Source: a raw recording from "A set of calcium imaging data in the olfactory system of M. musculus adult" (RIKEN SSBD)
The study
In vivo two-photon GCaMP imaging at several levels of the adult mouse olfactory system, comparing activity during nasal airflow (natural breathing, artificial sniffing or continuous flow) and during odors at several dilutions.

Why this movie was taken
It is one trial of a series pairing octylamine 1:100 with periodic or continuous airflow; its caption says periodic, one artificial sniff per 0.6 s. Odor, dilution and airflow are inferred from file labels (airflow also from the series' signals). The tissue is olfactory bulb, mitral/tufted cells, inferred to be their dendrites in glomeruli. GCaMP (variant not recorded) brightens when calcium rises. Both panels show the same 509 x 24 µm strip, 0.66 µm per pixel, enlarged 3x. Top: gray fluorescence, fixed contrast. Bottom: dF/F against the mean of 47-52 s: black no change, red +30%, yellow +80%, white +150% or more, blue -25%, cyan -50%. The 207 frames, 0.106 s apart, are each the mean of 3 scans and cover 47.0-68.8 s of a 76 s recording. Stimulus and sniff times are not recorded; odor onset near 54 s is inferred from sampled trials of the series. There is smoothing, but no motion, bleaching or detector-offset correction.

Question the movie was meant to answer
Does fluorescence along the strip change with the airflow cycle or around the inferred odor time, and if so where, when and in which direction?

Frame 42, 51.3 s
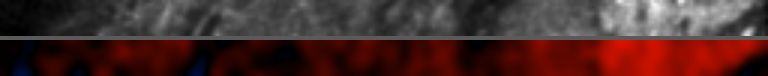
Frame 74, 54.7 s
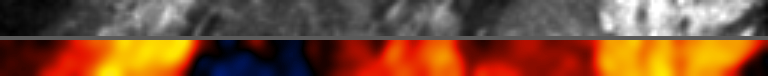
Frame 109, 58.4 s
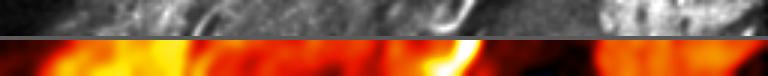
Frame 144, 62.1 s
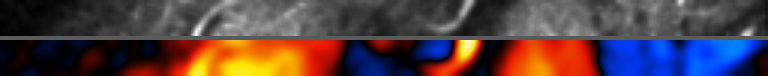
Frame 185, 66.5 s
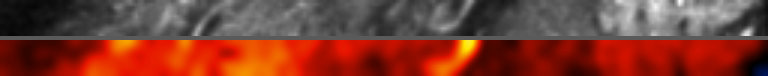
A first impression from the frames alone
Order of recruitment by odor predicts the sign of activity after odor: early territories are suppressed or silent, late ones stay excited. The activity maps at 54.7 s and 61.3 s are nearly complementary. Tufts already strongly raised at 54.7 s (bright territory, opposite-end tufts, the central part beside the hooked process) are at or below baseline at 61.3-62.6 s. Tufts still low or weak at 54.7 s, which surge at 54.9-55.2 s (neighbor, the other central part), are those raised after odor, with borders in nearly the same places. Both late groups are strongly odor-responsive by 55.0 s, so response versus no response does not explain the sign. Established: strongly driven glomeruli tend to respond earlier, and interglomerular inhibition can delay weaker ones. Inference: late territories are excited and inhibited together and are released when odor ends, while early ones are left with reduced glutamate release, inhibition or after-hyperpolarization. The notes treat delay and inversion separately; this would be one rule linking them.

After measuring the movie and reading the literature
First-sniff response order foreshadows brief after-odor map
In one small strip of a mouse's olfactory bulb, the patches that lit up first when an odor arrived tended to be the dimmest for a second or two after it left, and later patches brighter, but whether a patch ended above or below its starting level depended on the trial, and five patches are too few to call it a rule.

The strict rule, early territories silent or suppressed and late ones excited after odor, holds in 5/5 territories of this movie but only 3/5 in each of two repeats. Tests needed for a rule (many glomeruli, other odors, input imaging) could not be run here.

When octylamine reaches the strip, the tufts of mitral/tufted dendrites do not light together. The bright territory (R), the other central tuft (C) and the left-end tuft (A) reach half of their first response at 54.66-54.72 s, the neighbour (N) at 54.79 s and the late central part (B) at 54.92 s. After odor, over two whole sniffs, they sit at -37, -7, +1, +22 and +51%. The map at 54.7 s is nearly the negative of the later one (r = -0.80), and the match is lost within 0.2 s. Drift, saturation, brightness, response size, threshold and reference window do not explain it. Averaging of scans limits timing: A, C and R differ by less than a frame.

Two trials with continuous airflow keep the order (9/10 territory pairs each; rho 0.9, p=0.083), and latency in any trial predicts after-odor level in another (rho 0.9-1.0, 6/6). But early A ends at +18 and +14%, above late N at +6 and -4%, and without B and R no correlation remains in these trials (0.10, 0.02). The relation fades within two to four seconds. These are the same five territories, so the repeats show stability of the strip, not generality.

The proposed mechanism, late tufts inhibited during odor and then released, matches what is seen only in N in the periodic trial: at -1% through the odor, it reaches +60% after offset with larger sniff-locked waves than before (37 vs 23%). In the continuous trials N is not held down and does not rebound. B is excited throughout and lags R on later pulses (0.14-0.21 s, 3/3); glomerulus-specific input, known to vary in latency and decay (PMC8059884), could account for it, although an offset bump in main (81 vs 65%) leaves room for release. R's suppression is seen in 3/3. Inhibition itself was never measured.

I commit to a few glomeruli with separate dynamics whose onset order happens to line up (about 60%), over a single latency rule (about 15%); the ordering's repeatability and its survival of amplitude controls count against me.

Inverted after-odor maps in these dendrites, with release from inhibition suggested, are already published (PMC13066794), and latency is linked to sign during odor (PMC12236928). What I did not find in print is onset order predicting after-odor level. The source paper was not retrievable; going by the file label, its Figure 8/S8 may show such trials.

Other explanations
1. A real latency rule through release of late territories from inhibition (about 15%). For: 10/10, 9/10 and 9/10 ordered pairs; robust to threshold, row half, amplitude and F0. Against: the sign holds in only 11/15 territory-trials; A and N reversed in 2/2 repeats; B is not suppressed during odor; nothing left without B and R in repeats. Needed tests that cannot be run here: many glomeruli, other odors and dilutions, glutamate imaging.
2. Shared slow kinetics or lingering odor (octylamine is a sticky amine, established knowledge), late onset and slow decay being one low-pass property (about 15% as main cause; may contribute to B and H). For: the hook reaches half maximum only at 55.5-55.7 s and stays at +78 to +112% after odor in 3/3. Against: N and B step up at offset in main; it does not explain R's suppression.
3. Generic inverted ON/OFF afterimage as in PMC13066794 (about 10% as main cause). For: onset-frame map vs post -0.63 to -0.82 at frames 73-74. For, in repeats: steady ON map excluding the hook -0.51, -0.57. Against: in main the steady map gives 0.16 (0.03 without hook).
4. Brightness, airflow drive, display or averaging, <5% as sole cause. F0 rho -0.20 to -0.35 (n.s.); drift, saturation and clipping excluded. The 3-scan averaging limits timing and makes the R-C-A differences sub-frame, but cannot make the 0.11-0.28 s lags or the signs. Detector offset is not subtracted: magnitudes may be off.
5. One sniff phase caught by the chosen frames: excluded by two-cycle averaging.

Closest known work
Nearest: PMC13066794 (opened, passages): Thy1-GCaMP6f M/T glomerular dendrites, hundreds of glomeruli, 5 s odors; ON and OFF maps anticorrelated, with suppression of active glomeruli after offset and rebound of those suppressed during odor; release from inhibition proposed. Same: inverted after-odor map in M/T dendrites, same mechanism. Differs: predictor is the ON response, not first-sniff latency; no such latency analysis in the passages read. Left as new: only the onset-order link, in 5 territories.
PMC12236928 (opened, passages): early glomeruli excite their M/T cells, later ones are suppressed by them within a sniff. Same: latency linked to response sign. Differs: sign during odor, not after.
PMC8059884 (opened, passages): glutamate input to M/T dendrites has glomerulus-specific latency, adaptation, facilitation and slow return after offset; Ca and glutamate time courses match. Same: input alone could give late, long-lasting territories. Differs: no latency-to-offset relation in the passages read.
PMC6397952 (opened, passages): ON/OFF-like M/T cells to concentration steps; no latency predictor found in passages.
PMC3610170 (opened, passages): apparent offset responses from sniff bursts in awake mice; here airflow is artificial (inferred from labels).
PMC11377060 (not opened; abstract): honey bee projection neurons with varied latencies and post-odor signatures.

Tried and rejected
Sniff-phase aliasing (two-cycle averages keep the effect); baseline brightness (n.s., partial -0.07 to -0.18); first-peak and steady amplitude (partial latency correlation stays 0.64-0.82); drift, repeated frames, saturation, clipping; choice of threshold, row half and reference window; treating pixels as independent (replaced by circular-shift/mirror nulls and 5-territory permutation). The absolute 20% threshold put R in main at 54.32 s because it catches the airflow cycle, so half-rise was used. The hook's 54.7 s half-rise reflects blur from its neighbour; it rises at 55.5-55.7 s and was left out of territory tests. Latency within single territories does not consistently predict the level (rho from -0.90 to +0.84), so there is no finer pixel-level rule. One script failed on syntax and was rerun. My first draft wrongly counted N in the first repeat (+6%, above baseline) against the sign rule; corrected.

